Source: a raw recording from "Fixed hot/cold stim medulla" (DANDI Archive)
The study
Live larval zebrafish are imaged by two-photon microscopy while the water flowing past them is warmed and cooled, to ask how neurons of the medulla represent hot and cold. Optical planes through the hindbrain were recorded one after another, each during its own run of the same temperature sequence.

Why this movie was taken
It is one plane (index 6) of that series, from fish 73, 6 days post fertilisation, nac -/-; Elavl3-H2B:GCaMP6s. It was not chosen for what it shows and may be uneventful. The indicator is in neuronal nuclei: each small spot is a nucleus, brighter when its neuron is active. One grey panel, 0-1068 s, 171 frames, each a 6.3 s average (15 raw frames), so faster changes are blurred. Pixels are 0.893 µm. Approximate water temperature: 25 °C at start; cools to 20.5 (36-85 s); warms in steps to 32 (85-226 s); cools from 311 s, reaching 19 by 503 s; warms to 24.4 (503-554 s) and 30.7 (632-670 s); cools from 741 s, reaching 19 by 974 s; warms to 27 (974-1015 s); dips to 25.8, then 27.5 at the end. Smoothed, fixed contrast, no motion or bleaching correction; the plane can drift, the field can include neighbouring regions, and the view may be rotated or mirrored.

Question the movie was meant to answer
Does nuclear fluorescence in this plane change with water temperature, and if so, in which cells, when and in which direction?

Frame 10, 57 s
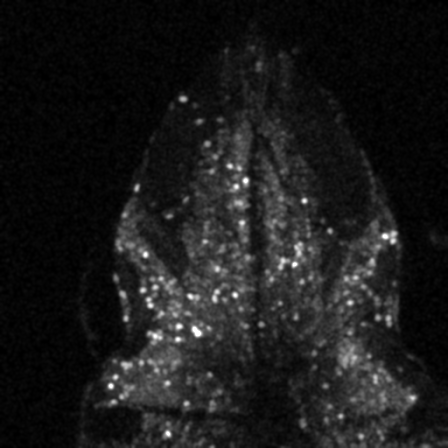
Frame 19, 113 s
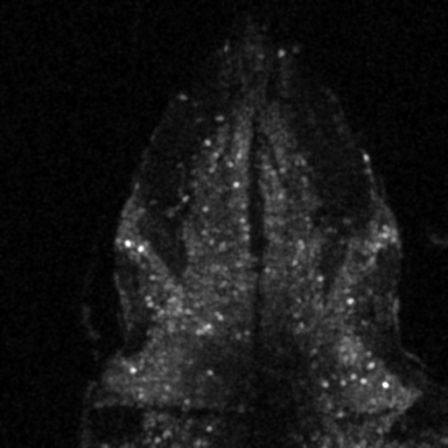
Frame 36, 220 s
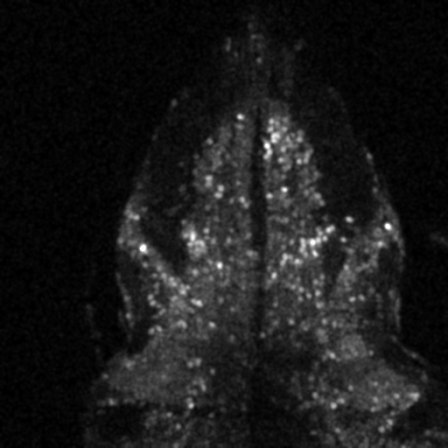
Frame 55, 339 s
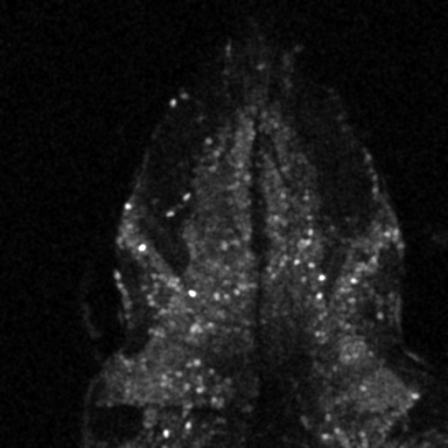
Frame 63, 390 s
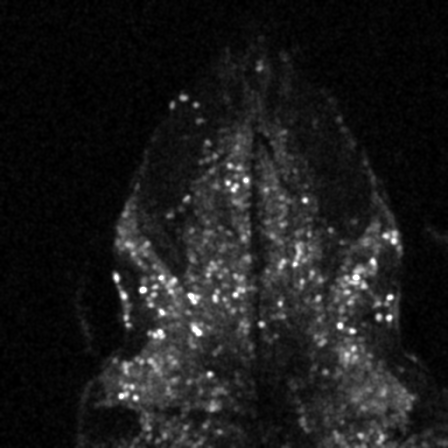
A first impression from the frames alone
Cold-on and warm-on nuclei sit side by side and swap activity at each temperature reversal. Seen: within this one group, a more lateral nucleus is bright in the cold response (57-88 s, 390-427 s, 905-942 s), while a spot about one or two nuclear diameters more medial is bright as the water warms (113-182 s, 547-609 s, 691-729 s, 1037 s). The earlier notes treated the warm cells as appearing mainly after the second warming, but the same place is already lit at 113-182 s, so the warm spot recurs in all three warm periods. By 113 s the water is only about 24 °C and the cold neighbour has faded. Inference: this could be a local opponent pair, perhaps with mutual inhibition, that turns a reversal into a fast switch. The warm spot fades during the hottest frames (214-239 s, 666-678 s), when the plane also shifts.

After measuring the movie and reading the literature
Neighbouring cold and warm cells, but no switch
In one plane of one fish hindbrain, two cells active in cooling water lie about 8-9 µm from a cell active mainly in warmer water, but only one of three rewarmings looks like a direct hand-over and the cells often brighten together, so there is no sign of an on/off switch.

Said first: the tests needed to prove or exclude inhibition (silencing, faster frames, an activity-independent marker) cannot be run here, and the search for focus-matched frames with a swap found none. So the slow alternation is not separated from focus. What can be tested goes against a switch.

The first reader saw a cold-active and a warm-active nucleus side by side near the cerebellar border. After linearising gamma and registering locally (drift about 4 px or less), this is one cluster of several nuclei. Two cold-period nuclei lie about 8-9 µm from W1, the brightest warm-period spot, and can be lit with a dip between them. The cold pair is strong in 3 of 3 coolings, and warm spots recur in all warm periods, including 100-188 s as the reader noted.

Only 1 of 3 reversals is a near-synchronous hand-over. At the second, the cold cells fade by about 464 s, while water still cools, and W1 starts at 533 s; this gap vanishes at the lowest threshold. At the third, W1 starts at 1017 s, after the cold cells go off at 955 and 985-992 s. Joint-on frames number 25 against 26.9 expected by independence, so activity is not mutually exclusive. All three cells rise at 13-25 s at a steady 24.8 °C.

Mutual inhibition predicts cold cells falling when W1 jumps. They rise at 19 of 22 jumps and fall at none. Fast correlation after unmixing is +0.27 against a null of about ±0.18, and +0.41 after removing jitter. Against my reading: it is only +0.16 without the start and the hot period (uncorrected), and -0.24 in the cold plateaus, becoming +0.07 after correction. Cold-warm neighbours elsewhere in the plane show about 0 at this distance.

The coupling is local: W1 is not positively tied to the plane median (-0.14). I therefore drop a plane-wide arousal signal; local shared input and residual light bleed remain.

Could the processing make it? Averaging over 6.3 s hides fast inhibition and can merge successive events into joint ones; 1.3 px smoothing adds bleed; clipping flattens the cold peaks; a single plane turns depth shifts into brightness. Warm frames do resemble a different depth (r 0.69), and W2 follows structure closely (88%), W1 less (31%).

Adjacency is not special: 196 cold- and 115 warm-preferring of 1000 spots, with pairing above or below chance depending on background treatment. Mixed spots occur in 4 of 5 other movies; this pair is testable in none.

Nearest opened work is mouse cortex with cool and warm cells in overlapping tissue; insects have cold-to-warm inhibition. What is left as new is one location. No paper on this dataset was found.

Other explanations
Focal shift as main cause of the slow alternation: about 20%. FOR: field structure changes with temperature (PC0 r 0.68); warm frames look more like plane 3 and less like plane 11 (difference versus temperature r 0.69); structure PCs explain 88% of W2 and about 60% of C1/C2. AGAINST: those PCs contain some activity; W1 is explained only 31%; C2 falls 224 to 85 at 936-961 s while PC0 moves only -0.093 to -0.077. The decisive test, a focus-matched C2/W1 swap, found no qualifying frame pair, so the slow alternation is not separated from focus.
Light bleed as cause of the positive fast coupling: about 20%. FOR: coupling is local; points about 9 px from W1 gave -0.06 to 0.50 by direction; unmixing leaves 25-28% of variance unfitted. AGAINST: it survives unmixing at three PSF widths.
Common z-jitter as cause of the coupling: about 5%; removing shift and structure-PC jitter raised it from 0.27 to 0.41, though a proxy is not a true z trace.
One sliding nucleus: under 2%.
Mutual inhibition or opponent flip-flop: about 5%. Needs fewer joint-on frames than chance and C falling when W1 jumps; 25 versus 26.9, and 0 of 22. Only the -0.24 in the cold plateaus leans its way, and it goes to +0.07 after jitter correction.
Independent cold and warm inputs with no local interaction: included in the 60%.

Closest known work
Nearest opened: PMC9946826 (passages), mouse posterior insular cortex two-photon imaging. SAME: cool-only, warm-only and broadly tuned neurons where cooling and warming responses overlap. DIFFERS: mouse cortex, skin stimulus; the passages read show no local opponent pair.
PMC4843090 (opened, passages), review of insect thermosensory processing. SAME: cold, warm and cold-warm central neurons, and warm neurons inhibited from cold receptors through local interneurons. DIFFERS: fly and cockroach antennal lobe.
PMC9831669 (not opened, abstract): mouse spinal inhibitory cells tuning cold sensitivity.
Zebrafish heat-swimming circuit work recalled from memory was not returned and is only a lead.
LEFT AS NEW: only the location, one zebrafish hindbrain cluster, with a weak local positive coupling of unknown cause.

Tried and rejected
First registration call failed on an unsupported argument, then repaired. Views at the wrong crop missed the group and are not used. NMF mixed focal change and activity. Focus-matched swap search found no qualifying pair: no support either way. Near versus far fast correlation from locally subtracted traces (-0.18 versus -0.11) rejected as biased; with raw or plane-median traces the 8-12 px bin is about 0, so the target's positive value is not typical of neighbouring cold-warm pairs. Above-chance pairing rejected because it flips with background treatment. My earlier arousal-like shared drive is withdrawn: the coupling is not plane-wide. My earlier statement that the second-reversal gap is firm is narrowed: it depends on threshold.

